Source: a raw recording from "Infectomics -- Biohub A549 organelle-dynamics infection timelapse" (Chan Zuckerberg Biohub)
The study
Live A549 human lung adenocarcinoma cells are imaged in 3D over time on Mantis, a combined label-free and light-sheet fluorescence microscope. With this marker, 81 fields each were filmed of an uninfected control (well B2), dengue virus at MOI 5 (B3) and Zika virus at MOI 5 (B4).

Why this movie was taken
It is one field of dengue well B3, part of a collection pairing label-free and fluorescence images across conditions; it was not chosen for what it shows. Left: fluorescence, green = CAAX-mScarlet (plasma membrane), magenta = H2B-IFP (nucleus). Right: label-free phase of the same field, one plane. No channel reports which cells are infected. There are 11 frames, 120 min apart, from 5 h to 25 h after infection (taking the archive's 'hours post perturbation' as the first frame); 0.260 µm per pixel. Fluorescence is a projection that may not span the cells' whole depth, reduced in size, gamma 0.7, with fixed contrast; the brightest parts can saturate. Bleaching, drift and focus were not corrected. Fields of one well can overlap, so they are not independent replicates.

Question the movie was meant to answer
What, if anything, changes in the cells' shape, membrane, nuclei and number between 5 and 25 h after dengue virus was added, and how does this compare with the uninfected and Zika wells?

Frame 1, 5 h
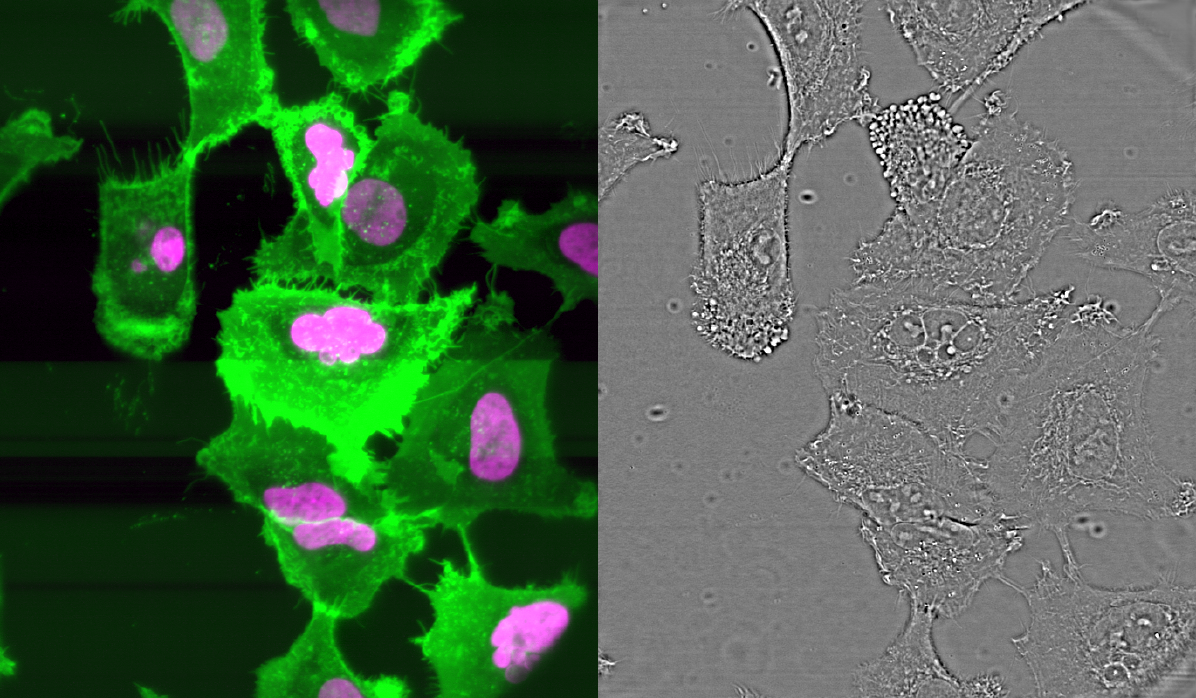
These are A549 lung epithelial cells, adherent and spread in a sparse patch. CAAX-mScarlet, held in the plasma membrane by its lipid anchor, outlines cell borders and protrusions, while H2B-IFP is built into chromatin and reports nuclear shape. Such cells normally spread, migrate and divide by remodelling actin and adhesions. Dengue is known to enter by endocytosis and replicate on rearranged ER membranes, with new virions usually appearing many hours later. The experiment asks whether that burden alters shape, nuclei or survival, but nothing here identifies infected cells.

At 5 h most cells are still flat and attached, with fine filopodia or retraction fibres along their edges and thin processes bridging neighbours. Two look different: a small upper cell and one end of an elongated cell are packed with refractile granules or blebs in phase, perhaps from stress or vigorous surface activity. The elongated cell also has small H2B-positive bodies beside its compact nucleus, probably micronuclei. Several nuclei are strongly lobed, notably in the central cell, suggesting earlier faulty division or polyploidy. Without an earlier frame or the control, I cannot attribute these features to virus. The abrupt brightness step across the central cell is an illumination or camera band, not a membrane difference.

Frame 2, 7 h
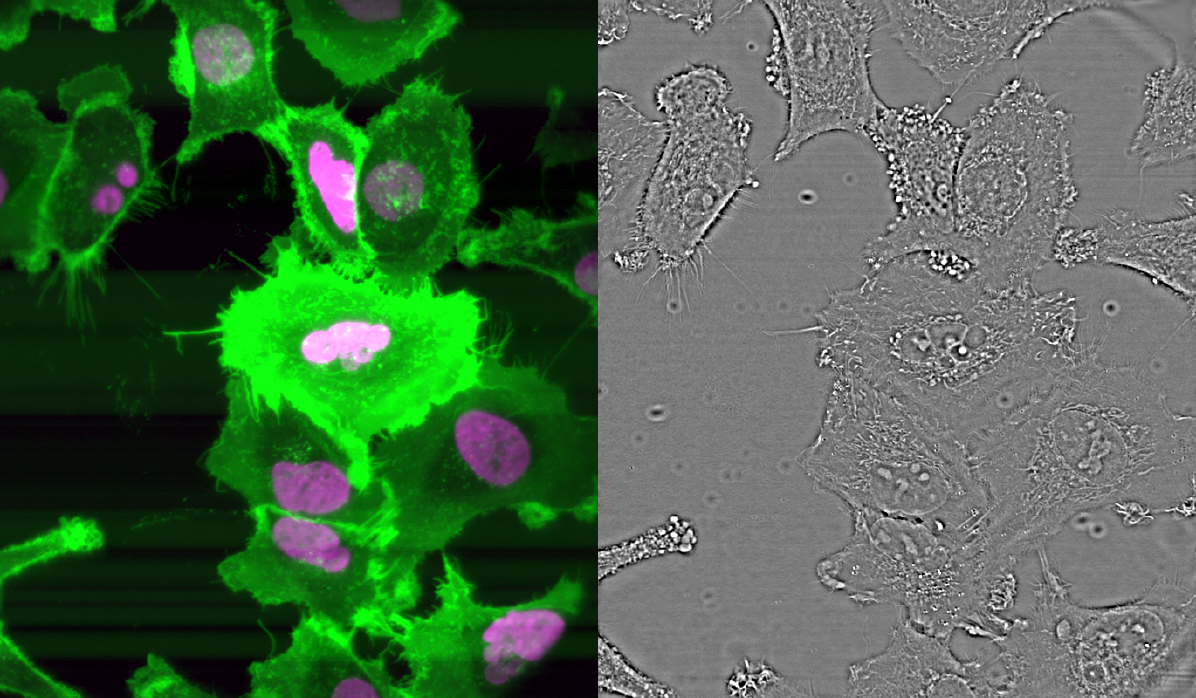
The cells are mainly migrating and reshaping over these two hours, with no mitosis or death visible in the field. The elongated cell has left its position. A spread cell with two small, separate H2B bodies now lies further up and to the left, with a ruffled lobe at one end and long fibres trailing toward the vacated ground. It is probably the same cell after crawling away, but two hours between frames leaves room for a newcomer. If so, its nuclear material is now in two more similar bodies.

The small upper cell has lost most of its surface granules in phase except near its edges, and its knobby nucleus has become a smoother wedge beside its neighbour. This favours reversible blebbing or ruffling over the start of death. The lower pair's nuclei have become rounder, probably as squeezing eased, so shape alone was weak evidence for polyploidy there. The central cell remains spread with a lobed nucleus. Its brighter membrane signal cannot be read as more membrane, because the illumination bands shifted. Nothing here points specifically to dengue.

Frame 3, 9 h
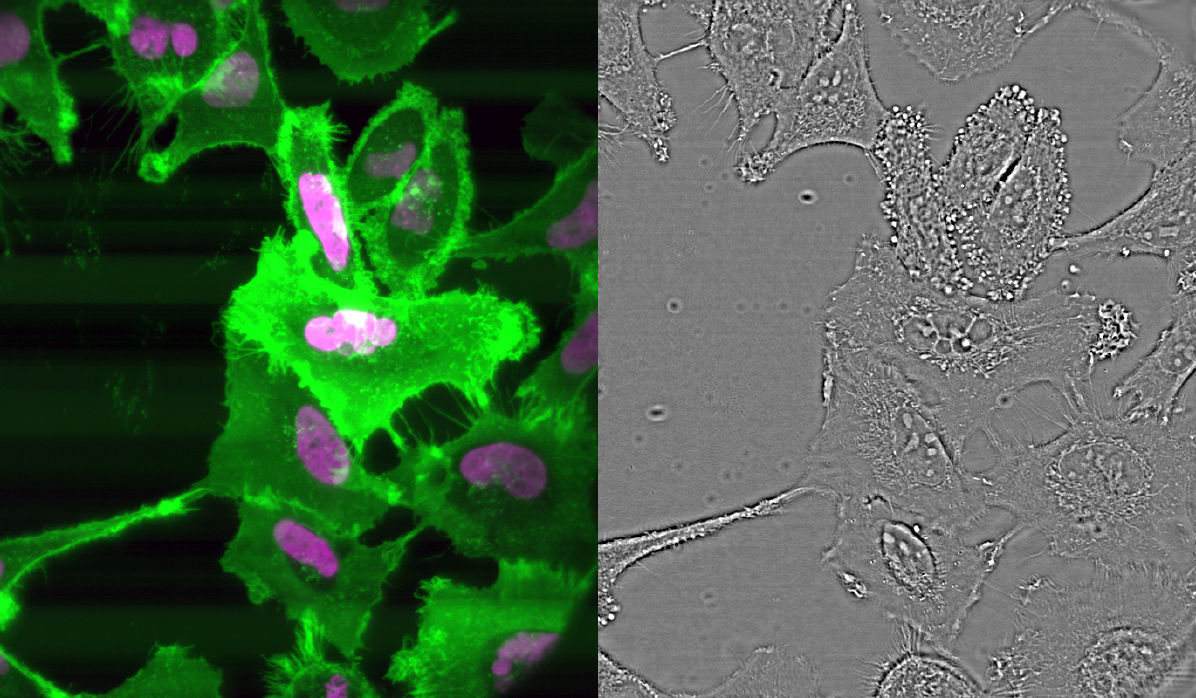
The cells are still dividing as well as migrating. The oval cell beside the small upper cell has been replaced by two closely apposed cells with a membrane between them and a smaller, equally dim H2B nucleus in each. They are probably daughters that divided and respread within the two-hour gap, though mitosis itself was not caught and a newcomer cannot be excluded. Their edges carry dense refractile blebs or ruffles, common after mitosis, but the undivided neighbour is covered too, so division alone does not explain them. That neighbour's granules fading and returning supports reversible surface activity.

The central cell is pulling back from its lower-right neighbour, leaving gaps spanned by retraction fibres while a ruffled lobe extends beyond. The lower pair's nuclei have elongated and turned as their cells reshape. A long process has grown from the left to reach this pair.

If the cell with two H2B bodies is the one now higher up, both bodies have enlarged, which fits binucleation better than the micronuclei I suggested. Continued division does not tell us whether these cells are infected.

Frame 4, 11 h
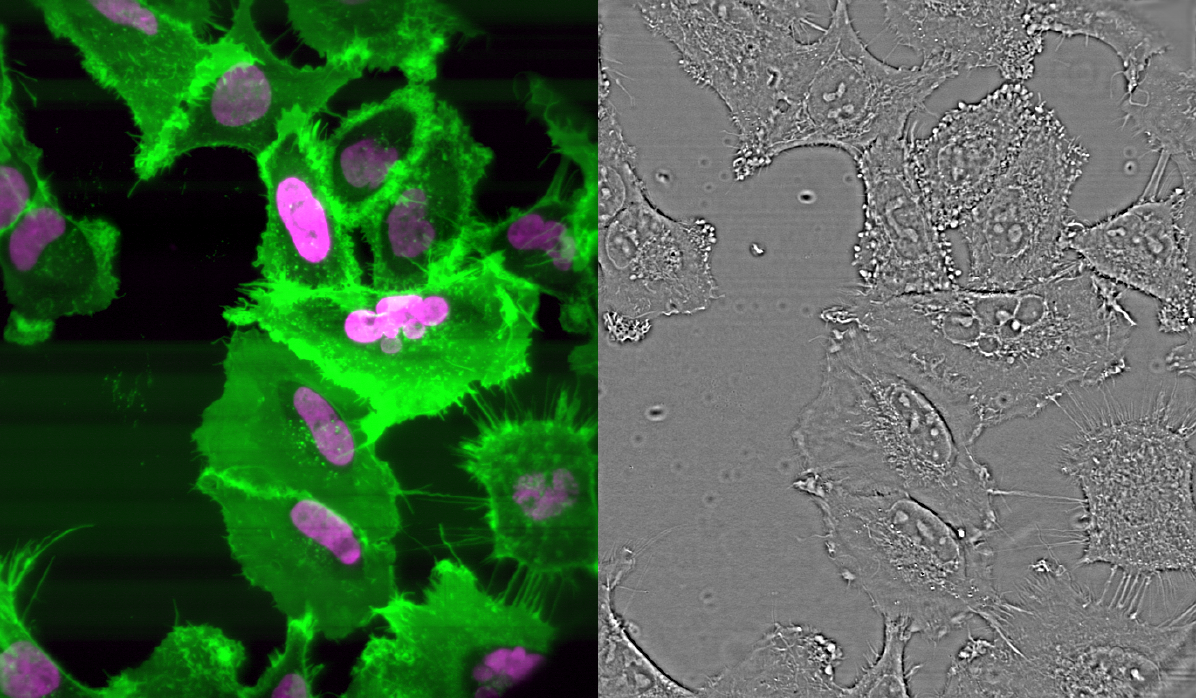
The large cell on the right is probably entering mitosis. It has drawn in from a broad, flat sheet to a compact body anchored by many straight retraction fibres, and its smooth oval nucleus has become mottled and ragged-edged in H2B. Its nuclear outline and nucleoli are no longer clear in phase, under a densely textured surface. Rounding with chromatin condensation would explain this, as cells dismantle their adhesions before dividing, but stress-driven contraction or early death is possible until its outcome is seen.

The two presumed daughters have flattened, with larger nuclei, distinct nucleoli and blebs now mostly at their rims, which supports division and re-entry into interphase. Their upper neighbour has also spread and lost central blebs, again showing that this blebbing is reversible.

The lower pair has spread too, after losing contact with the long process from the left. The central cell's nucleus keeps its bead-like lobes and small dim bodies while the cell reshapes, favouring a lasting nuclear abnormality over transient squeezing. It was already lobed at 5 h, so it is not evidence of a late viral effect.

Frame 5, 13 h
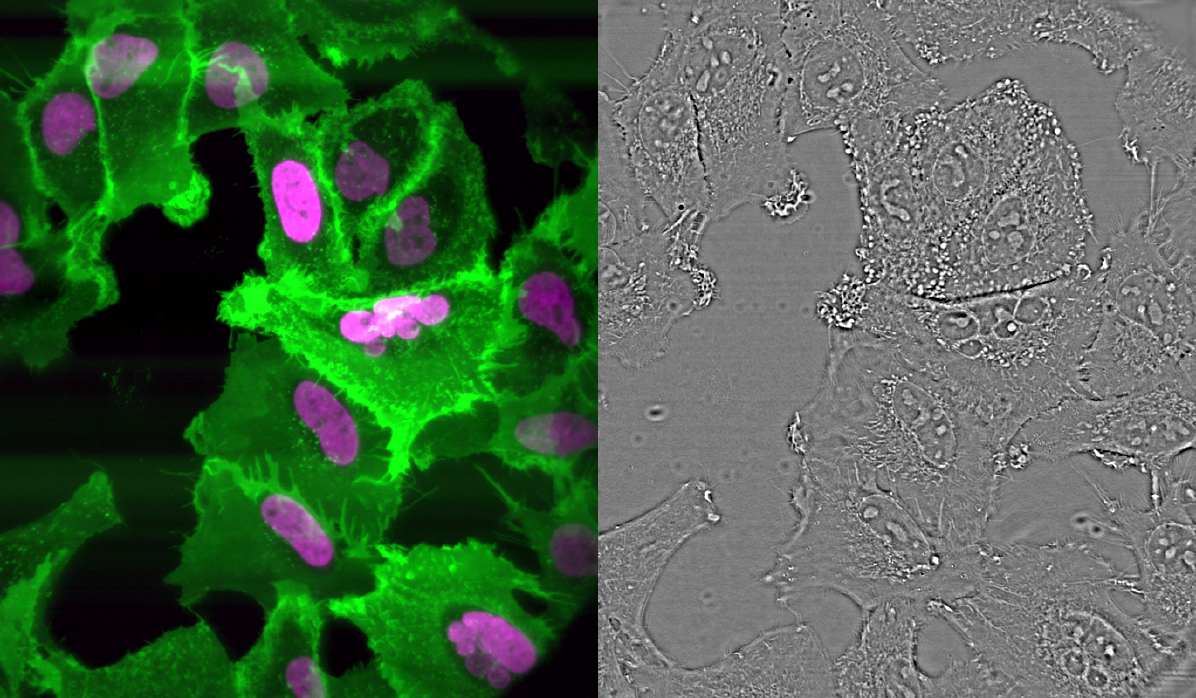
The large cell on the right has probably completed division, supporting mitotic entry over early death at 11 h. Two cells with similarly dim H2B nuclei now lie either side of its former centre, and nucleoli are visible in phase in both. They have probably rebuilt their nuclei and respread, although anaphase fell between frames, one nucleus is cut by the field edge, and newcomers cannot be excluded.

The epithelial cells are also closing up their patch, with membrane signal now over about 68% of the field against 61% at 11 h. At the upper left, cells have advanced into open ground and formed long, straight CAAX-mScarlet-marked borders, while ruffled lobes persist at free edges. The presumed earlier daughters and their neighbour remain beaded mainly along their outer rims, and now abut the central cell along a straight edge. The lower pair is still attached, but its lower member has drawn in, with fibres along the shared border.

The central nucleus remains beaded. The spread cell at the lower right likewise keeps the multilobed nucleus, with dimmer small bodies beside it, that it has carried since 5 h. Lasting nuclear abnormality is therefore not unique to one cell, and it is compatible with spreading. Division and spreading argue against widespread toxicity so far, not against infection.

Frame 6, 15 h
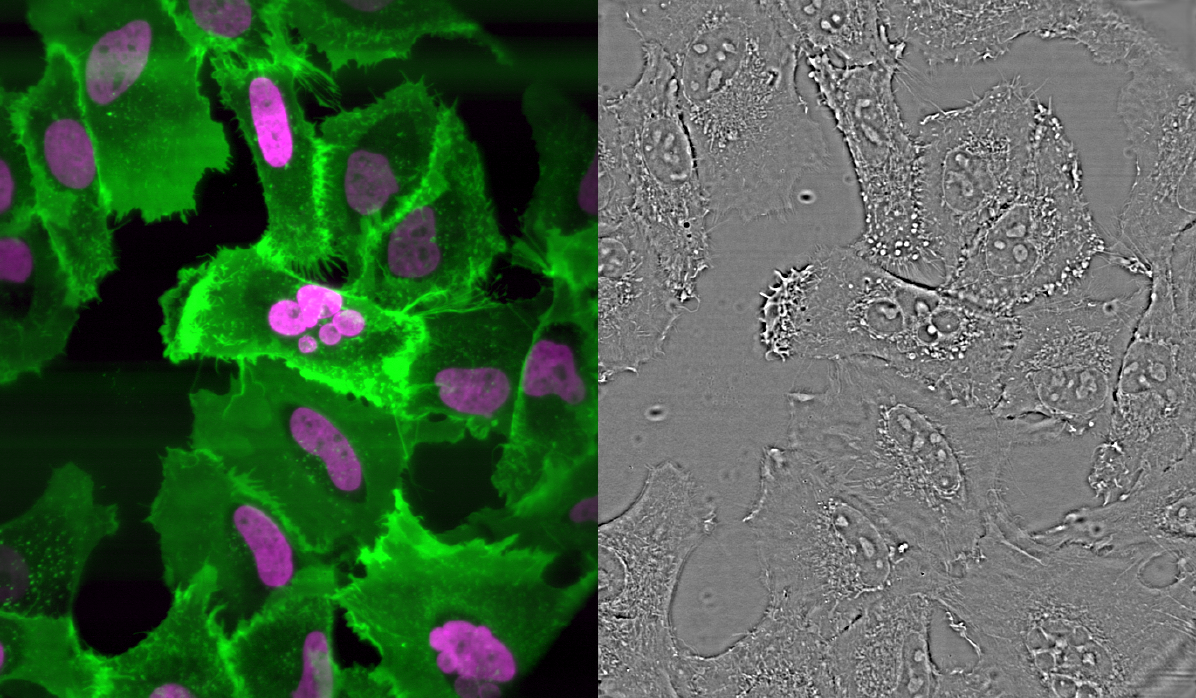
The epithelial cells are migrating and exchanging neighbours, with no clear mitosis or death. The central cell has polarised: its narrow ruffled lobe has become a broad CAAX-mScarlet-rich front with strong ruffles in phase, while its opposite edge has drawn in, leaving retraction fibres on the daughters' side. Actin-driven protrusion in front and adhesion release behind probably explain this. A neighbour from the right has moved into the vacated ground.

The cell with the bright H2B nucleus has elongated upward, trailing a spiky edge, and a gap has opened beside the presumed daughters, so their straight edge against the central cell was temporary. The patch as a whole is still filling, with membrane signal now over about 72% of the field. At the upper left, a ruffled lobe has given way to a broad, flat sheet.

The central nucleus has spread into rounder lobes, and the small bodies that were already present at its edge now stand clear of it; they are probably micronuclei or small extra nuclei. Migration may have rearranged existing lobes, and the H2B signal is less saturated, so this need not be new fragmentation. Motility and attachment persist, but infection remains unknown.

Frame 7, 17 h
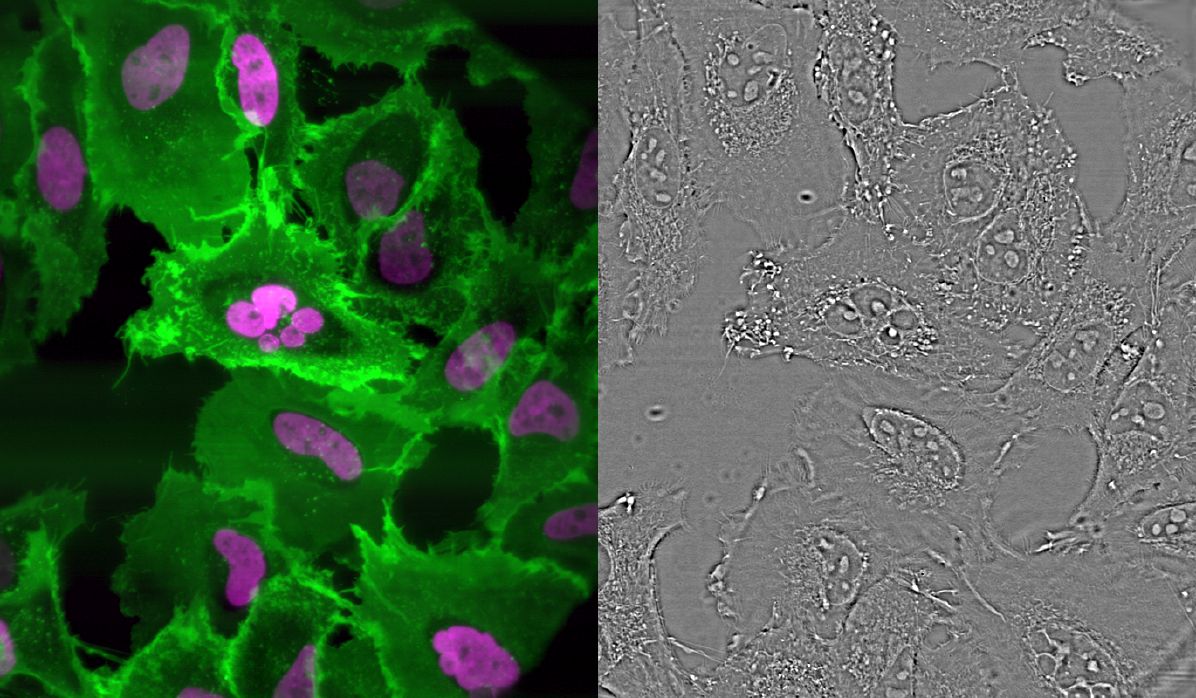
The central cell has lost its well-organised front but not its motility. Its broad band of CAAX-mScarlet-rich ruffles has broken into patches, with clustered blebs in phase and a fibre trailing from the tip, while the cell has widened upward and toward the daughters. Its leading-edge actin has probably lost coordination, as happens when a cell pauses or turns, though stress could look similar.

The cell with the bright nucleus has withdrawn its rear, leaving thin strands and a membrane-rich knot above the central cell. The flat upper-left cell has spread into the vacated ground and now touches both, so rear release by one cell opened space for another.

The central nucleus keeps the same two large joined lobes and three smaller bodies, arguing against ongoing apoptotic fragmentation. The lower pair's lower nucleus has bent into a kidney shape as its cell reshaped, probably under mechanical load. No mitosis or death is evident, and nothing here identifies infection.

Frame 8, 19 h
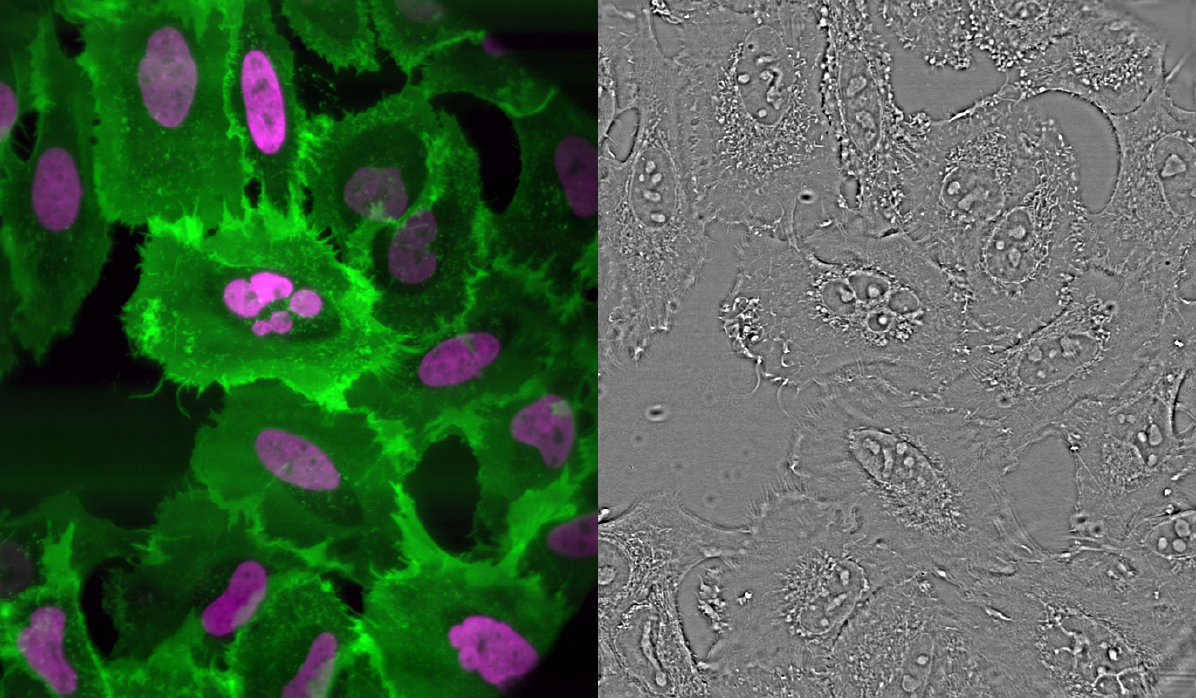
The central cell has stopped behaving like a migrating cell and is spreading in nearly all directions, which favours a pause or turn over stress at 17 h. Its clustered blebs have shrunk to a small ruffled patch at the old front, while fine CAAX-mScarlet-marked spikes now line much of its edge. The membrane knot above it is gone, and the cell with the bright nucleus has extended down again to meet it. Its nucleus still has two joined lobes and three smaller bodies, merely rearranged, so chromatin is not fragmenting further.

The lower pair's nuclei have straightened and rounded out, supporting reversible mechanical bending. Neighbours have extended around the gap to their right, narrowing it from roughly 300 to 180 µm² behind smooth, curved borders, probably under edge tension.

In phase, granules look denser around the nucleus of the flat upper-left cell, but not around its neighbours', so there is no general gathering of organelles. Dengue rearranges ER membranes into replication organelles in other work (PMC8540793), but neither channel reports ER here, and ordinary trafficking could explain one cell's change. No mitosis or death is evident.

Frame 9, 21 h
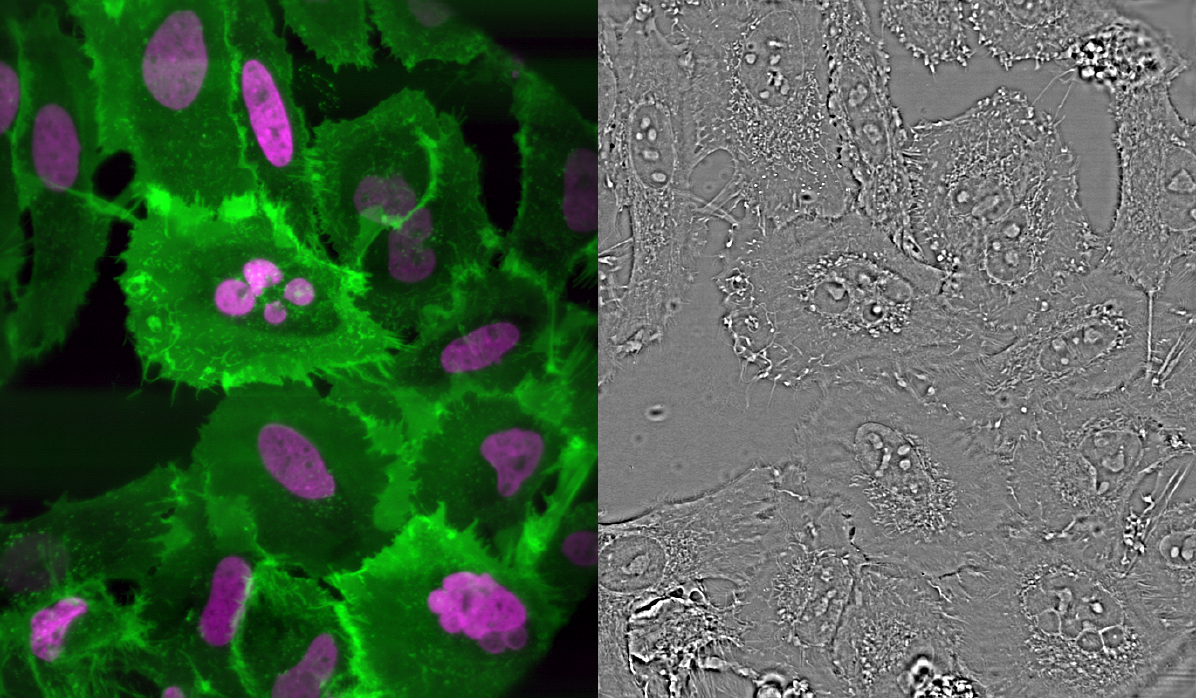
The epithelial cells have closed the gap to the right of the lower pair. Cells have spread across it and now meet along jagged CAAX-mScarlet-rich edges, probably by actin protrusion, though edge tension may also have helped.

Elsewhere cells are contracting, and one has probably died. At the upper right, a granular cell that was flat at 19 h has become a tight cluster of blebs in phase; the edge of a nucleus visible there before has gone, leaving two H2B specks of only 2–3 µm². Chromatin loss on this scale points to death rather than division, the field's first probable loss, but it is not proof of dengue. At the lower left, another cell has pulled into a compact, strongly textured body with radiating fibres. Its long nucleus has shrunk from about 240 to 175 µm² and brightened with little change in total H2B, so its chromatin has condensed; it may be entering mitosis, as the cell at 11 h probably did, but early death would look similar. Refractile rounded bodies at the lower border could be dying or dividing.

The central cell shows two small nuclear bodies instead of three, through merging or overlap. The lower-right nucleus is now more deeply lobed, while its cell stays spread, which argues against apoptosis there.

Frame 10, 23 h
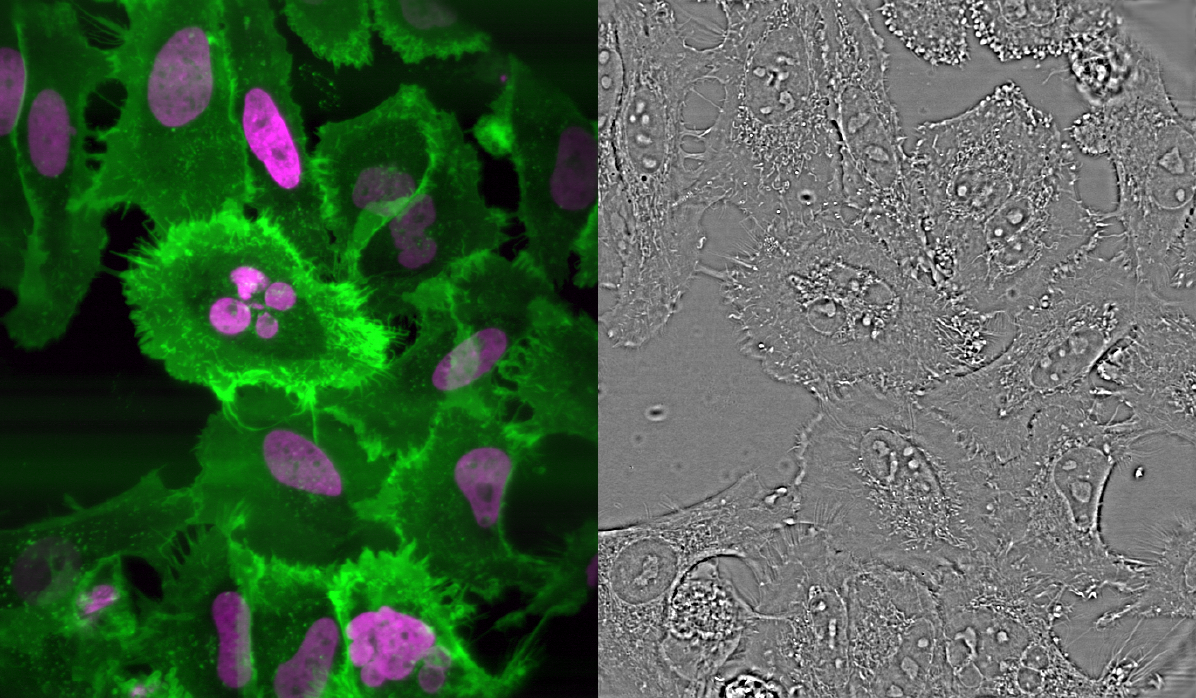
The epithelial sheet is loosening again as cells change direction. The multilobed-nucleus cell has moved down and toward the lower pair, and a gap has opened behind it and to the right of the wedge-nucleus cell, whose free edge is smooth and concave, probably under actomyosin tension. The gap closure at 21 h was local, not lasting monolayer formation.

The central cell is drawing its lower margin off its neighbour, leaving CAAX-mScarlet-marked fibres, with dense ruffles on its right side. Its two large nuclear lobes now look separated, with a small dim H2B piece between them; stretching of the nucleus could explain this, without clear chromatin condensation.

The contracted lower-left cell has become a coarse, granular ball with a small, compact H2B body. Mitosis remains possible, but the texture leans toward death. The upper-right bleb cluster persists without respreading and has only a speck of H2B nearby, which also favours a dying cell or remnant. Most cells stay attached, and dengue cannot be assigned as the cause.

